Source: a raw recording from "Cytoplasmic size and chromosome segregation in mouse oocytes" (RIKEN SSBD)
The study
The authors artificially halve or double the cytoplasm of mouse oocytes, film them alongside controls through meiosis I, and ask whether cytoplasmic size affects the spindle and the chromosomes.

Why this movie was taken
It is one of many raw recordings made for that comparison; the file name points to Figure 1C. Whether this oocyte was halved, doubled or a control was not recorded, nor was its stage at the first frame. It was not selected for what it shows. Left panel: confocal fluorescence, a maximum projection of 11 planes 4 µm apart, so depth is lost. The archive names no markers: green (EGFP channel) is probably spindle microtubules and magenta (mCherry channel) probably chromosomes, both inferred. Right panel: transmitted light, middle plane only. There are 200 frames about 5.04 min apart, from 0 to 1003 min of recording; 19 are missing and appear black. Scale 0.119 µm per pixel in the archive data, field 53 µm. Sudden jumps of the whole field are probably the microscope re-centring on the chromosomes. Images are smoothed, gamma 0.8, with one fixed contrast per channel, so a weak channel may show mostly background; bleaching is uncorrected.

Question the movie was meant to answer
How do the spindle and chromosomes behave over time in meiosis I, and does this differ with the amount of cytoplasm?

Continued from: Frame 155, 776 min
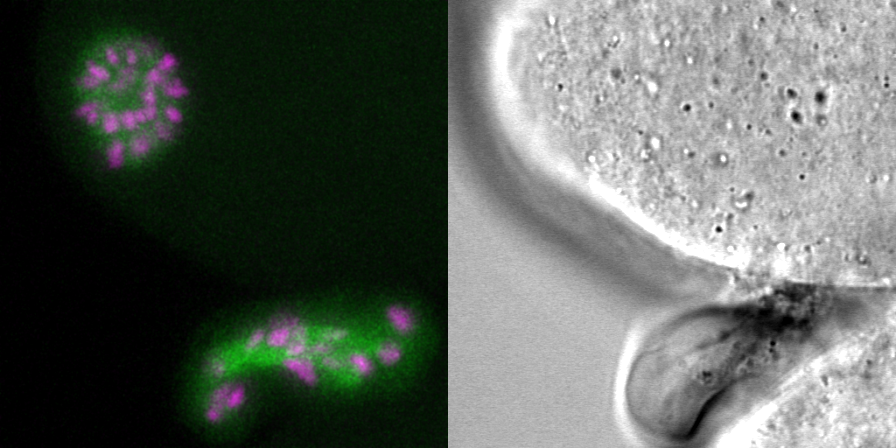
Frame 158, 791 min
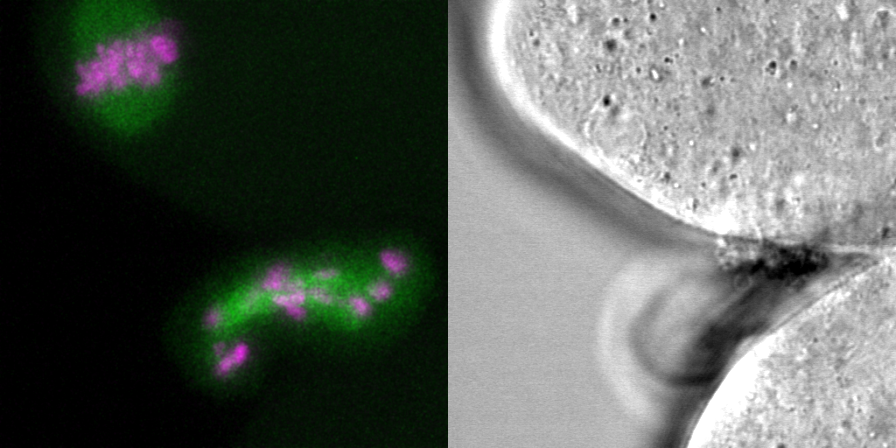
The oocyte has a bipolar meiosis II spindle with an aligned plate, and that spindle has now turned from end-on to side-on. The rosette is foreshortened at 781 min, becomes an oblique disc flanked by the probable microtubule marker at 786 min, and by 791 min is a band about 13 by 5 µm with marker on both sides. The band is about as long as the disc was wide, so the same plate was probably turned by close to 90° within 15 min, which strongly supports the end-on reading since 741 min. The far pole is cut off by the field. Sisters remain together, consistent with metaphase II arrest.

The polar body and nearby oocyte margin barely turn, which favours spindle rotation inside the oocyte, perhaps through actomyosin forces or cytoplasmic flow, although the oocyte could roll beneath the polar body.

The polar-body chromosomes keep their order along the bent marker zone. The two lobe pieces seen apart at 776 min overlap again, further evidence against segregation.

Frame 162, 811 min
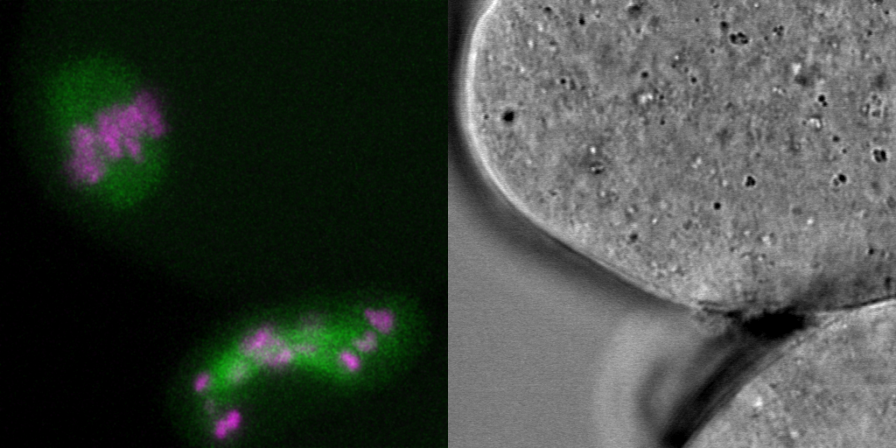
The oocyte keeps its meiosis II spindle side-on and bipolar. With both poles now in view, the probable microtubule marker forms a barrel about 18 by 12 µm around a plate roughly 14 by 6 µm. The plate loosens slightly by 806-811 min, with dyads jutting from its faces, but no sister sets part. This continues to fit metaphase II arrest, probably held by Emi2, with the loosening reflecting dyad oscillation or slight tilt.

The spindle has stopped turning in the image plane: the barrel's axis holds within about 3° from 796 to 811 min. The band of dyads skews by about 15° within it, which fits the jutting dyads rather than rotation of the whole spindle. The axis runs roughly parallel to the nearest cortex, a few micrometres inside the outline, resembling the usual arrested arrangement in mouse oocytes.

The polar body keeps its chromosome order along the bent marker zone, without a plate, and turns by only 2-3°. A few bodies dim or overlap, probably through depth changes; the focus shift after 796 min prevents judging its lobe.

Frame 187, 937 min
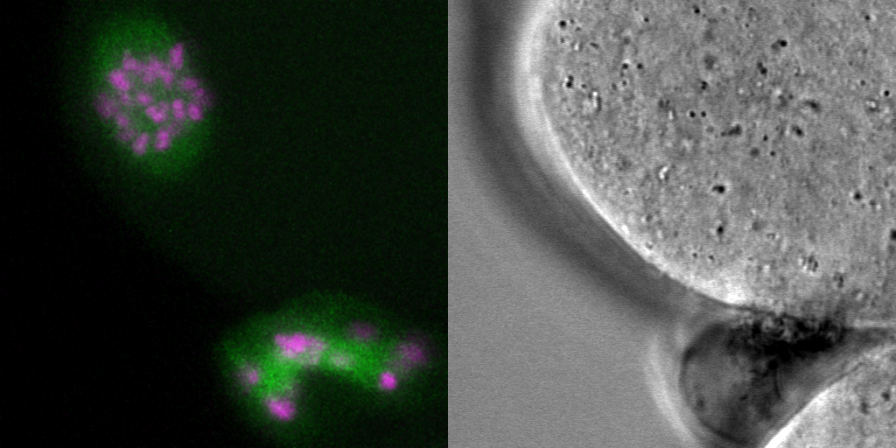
The oocyte keeps its meiosis II dyads together while its spindle probably turns back toward an end-on view, more slowly than its turn before 791 min. The plate stays side-on through 852 min, though one faint dyad lies off it at 832 min and is no longer distinguishable there by 852. It broadens at 877-897 min, opens into an oblique ring at 917 min, and becomes a rosette of roughly 20 bodies, about 13-14 µm wide, by 937 min. The two apparent rows at 917 min are not anaphase, since they join at their ends and no sister sets move apart. Arrest therefore still fits. However, the probable microtubule marker remains about 19 µm long and extends past the rosette at both ends, so tilt is incomplete or some dyads have spread along the spindle.

The polar body keeps its chromosomes condensed and broadly ordered along a more sharply bent marker zone, without a plate. Its lobe persists and looks rounder. Granules reach well into the lobe at 897 min, consistent with organelles entering, but changing focus leaves their progress uncertain.

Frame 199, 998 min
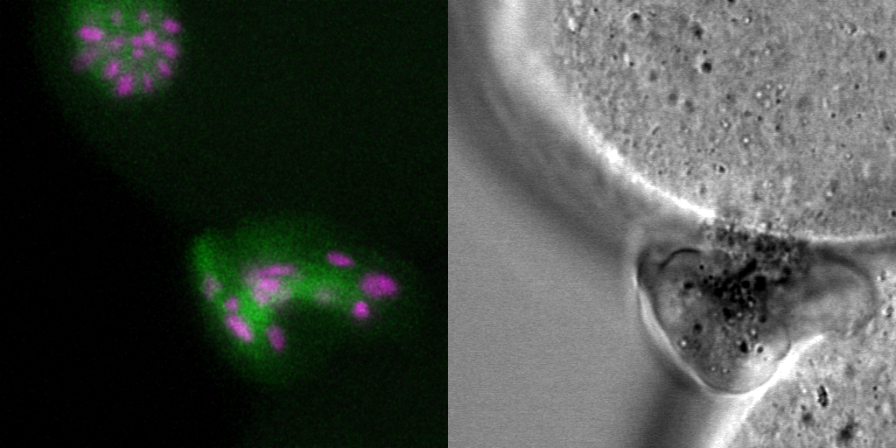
The oocyte remains arrested with its meiosis II dyads together, and its spindle has probably completed the turn to end-on. The rosette of roughly 20 bodies persists through every view, about 12-14 µm across. The probable microtubule marker no longer projects clearly beyond it by 988 min, whereas it reached about 19 µm at 937 min. This favours incomplete tilt, not dyads spread along the spindle, as the reason for that earlier extension. At 958 and 988 min, a smooth patch in the granular cytoplasm coincides with the rosette just inside the cortex, as expected where a spindle excludes larger organelles. No sister set parts, still consistent with Emi2-held arrest.

The polar body's lobe now contains granules and vesicles almost to its tip, strengthening the case that organelles have entered, although sharper focus at 998 min reveals more of them. Condensed chromosomes spread as separate bodies along the lobe, possibly carried by changing cell shape, while the bent marker zone still forms no plate. A second, straight strip of marker runs along the lobe's free margin, clear from about 948 min. It may be a microtubule bundle under the cortex, or a folded edge seen through more cytoplasm; it forms no plate either.

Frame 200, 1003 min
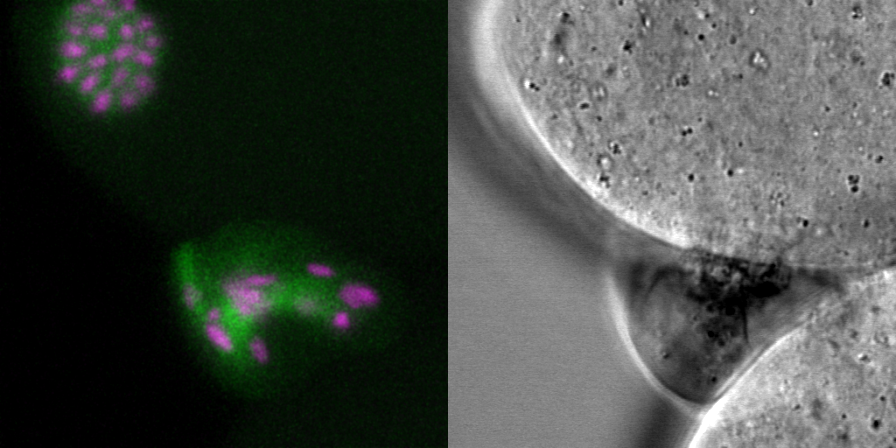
The oocyte ends the recording still holding its meiosis II dyads together, nearly 8 hours after anaphase I became visible and more than 5 hours after its bipolar spindle first appeared. About 20 bodies now resolve more evenly across the rosette, with the probable microtubule marker filling the gaps and no pole projecting sideways. Fewer overlaps than at 998 min suggest a slightly more exact end-on view. One edge is cut off, so the count is approximate, but no sister sets part. Stable metaphase II arrest, probably through Emi2, remains the best reading, although Emi2 itself was not tested.

The polar-body chromosomes keep their order and spacing as the whole field shifts, and the bent marker zone still forms no plate, so they are not visibly being segregated. The transmitted-light focus has changed, so the apparent loss of its far lobe is not evidence of retraction. Because this oocyte's volume class is unknown, its course cannot by itself show an effect of cytoplasmic size.

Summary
The oocyte went from prophase I to an apparent metaphase II arrest. Its nuclear envelope broke down between 25 and 35 min, mixing condensed bivalents with cytoplasm. The probable microtubule marker then built a mass among them by 76 min, probably through chromatin-driven nucleation and acentriolar organizing centres. This array moved from about 26 µm to 16 µm from the nearest cortex by 237 min and about 13 µm by 363 min, then almost stopped. The bivalents rearranged for hours around it. They looked band-like at 489 min, scattered at 499-504 min and band-like at 509 min, so tilt obscures when they aligned.

Homologues had separated by 524 min, as expected after APC/C activation and separase cleavage of arm cohesin. Anaphase began with the spindle nearly parallel to the cortex, which notched opposite its middle; by 539 min one set lay in a protrusion. The sets reached 27-29 µm apart while a furrow narrowed the central spindle from 544 min; its microtubule link was no longer visible at 615 min.

The oocyte's chromosomes stayed condensed without a nucleus. A new spindle assembled by 635 min and formed a bipolar plate by 680 min. That plate turned repeatedly but sisters stayed together to 1003 min, consistent with Emi2-held arrest. The polar-body chromosomes formed no plate.

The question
The movie answers this partly. It shows the sequence in meiosis I: a mostly rounded array with dispersed bivalents and an interval of bipolar shape near 323 min (76-469 min), transient bands (489 and 509 min), then homologue separation about 8 hours after envelope breakdown (524-549 min), with no evident laggard or bridge. The array approached the cortex, although flattening or rolling of the oocyte may contribute. The depth-lost projection and tilt leave bipolarization, alignment and spindle size uncertain, and normal chromosome number was not verified.

It does not answer whether cytoplasmic amount matters. The field never contains the whole oocyte and its volume class was not recorded. Its visible outline fits a circle about 70-76 µm across, within the 70-80 µm given for mouse oocytes [PMC4728387], whereas another recording of the set shows an oocyte about 52 µm across. This one is therefore probably near normal volume, but a single oocyte is no comparison. Halved, control and doubled oocytes must be measured together.

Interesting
1. The meiosis I spindle lay parallel to the cortex as anaphase began (519-524 min), and probably swung outward as the furrow formed. Another oocyte of the set also divided from a parallel spindle with a notch opposite its middle. Later the meiosis II plate turned from end-on to side-on at 776-791 min, while the polar body turned only about 4°, and was end-on again by 937-1003 min. The spindle may be weakly anchored and moved by actin or cytoplasmic flow; whether the oocyte rolled is not known. Track organelles and cortical actin in 3D, and inhibit Arp2/3.

2. The polar body kept condensed chromosomes and a persistent marker zone, yet formed no plate through 1003 min, although it pivoted by about 50° in the cleft between 726 and 791 min. In another recording of the set, a freer, rounder polar body built a bipolar spindle with most chromosomes in a plate. Polar bodies can therefore hold enough spindle-organizing factors, which makes confinement of this one more likely as the cause, though still a guess. Image tubulin, pole proteins and a Cdk1 sensor there, and compare confined with unconfined polar bodies.

3. The polar body's smooth lobe (726-776 min) later contained granules almost to its tip (998 min). Cytoplasm may have entered before organelles. Confidence is moderate to low because focus changed. Test with 3D imaging of labelled mitochondria, membrane and myosin, with and without myosin inhibition.

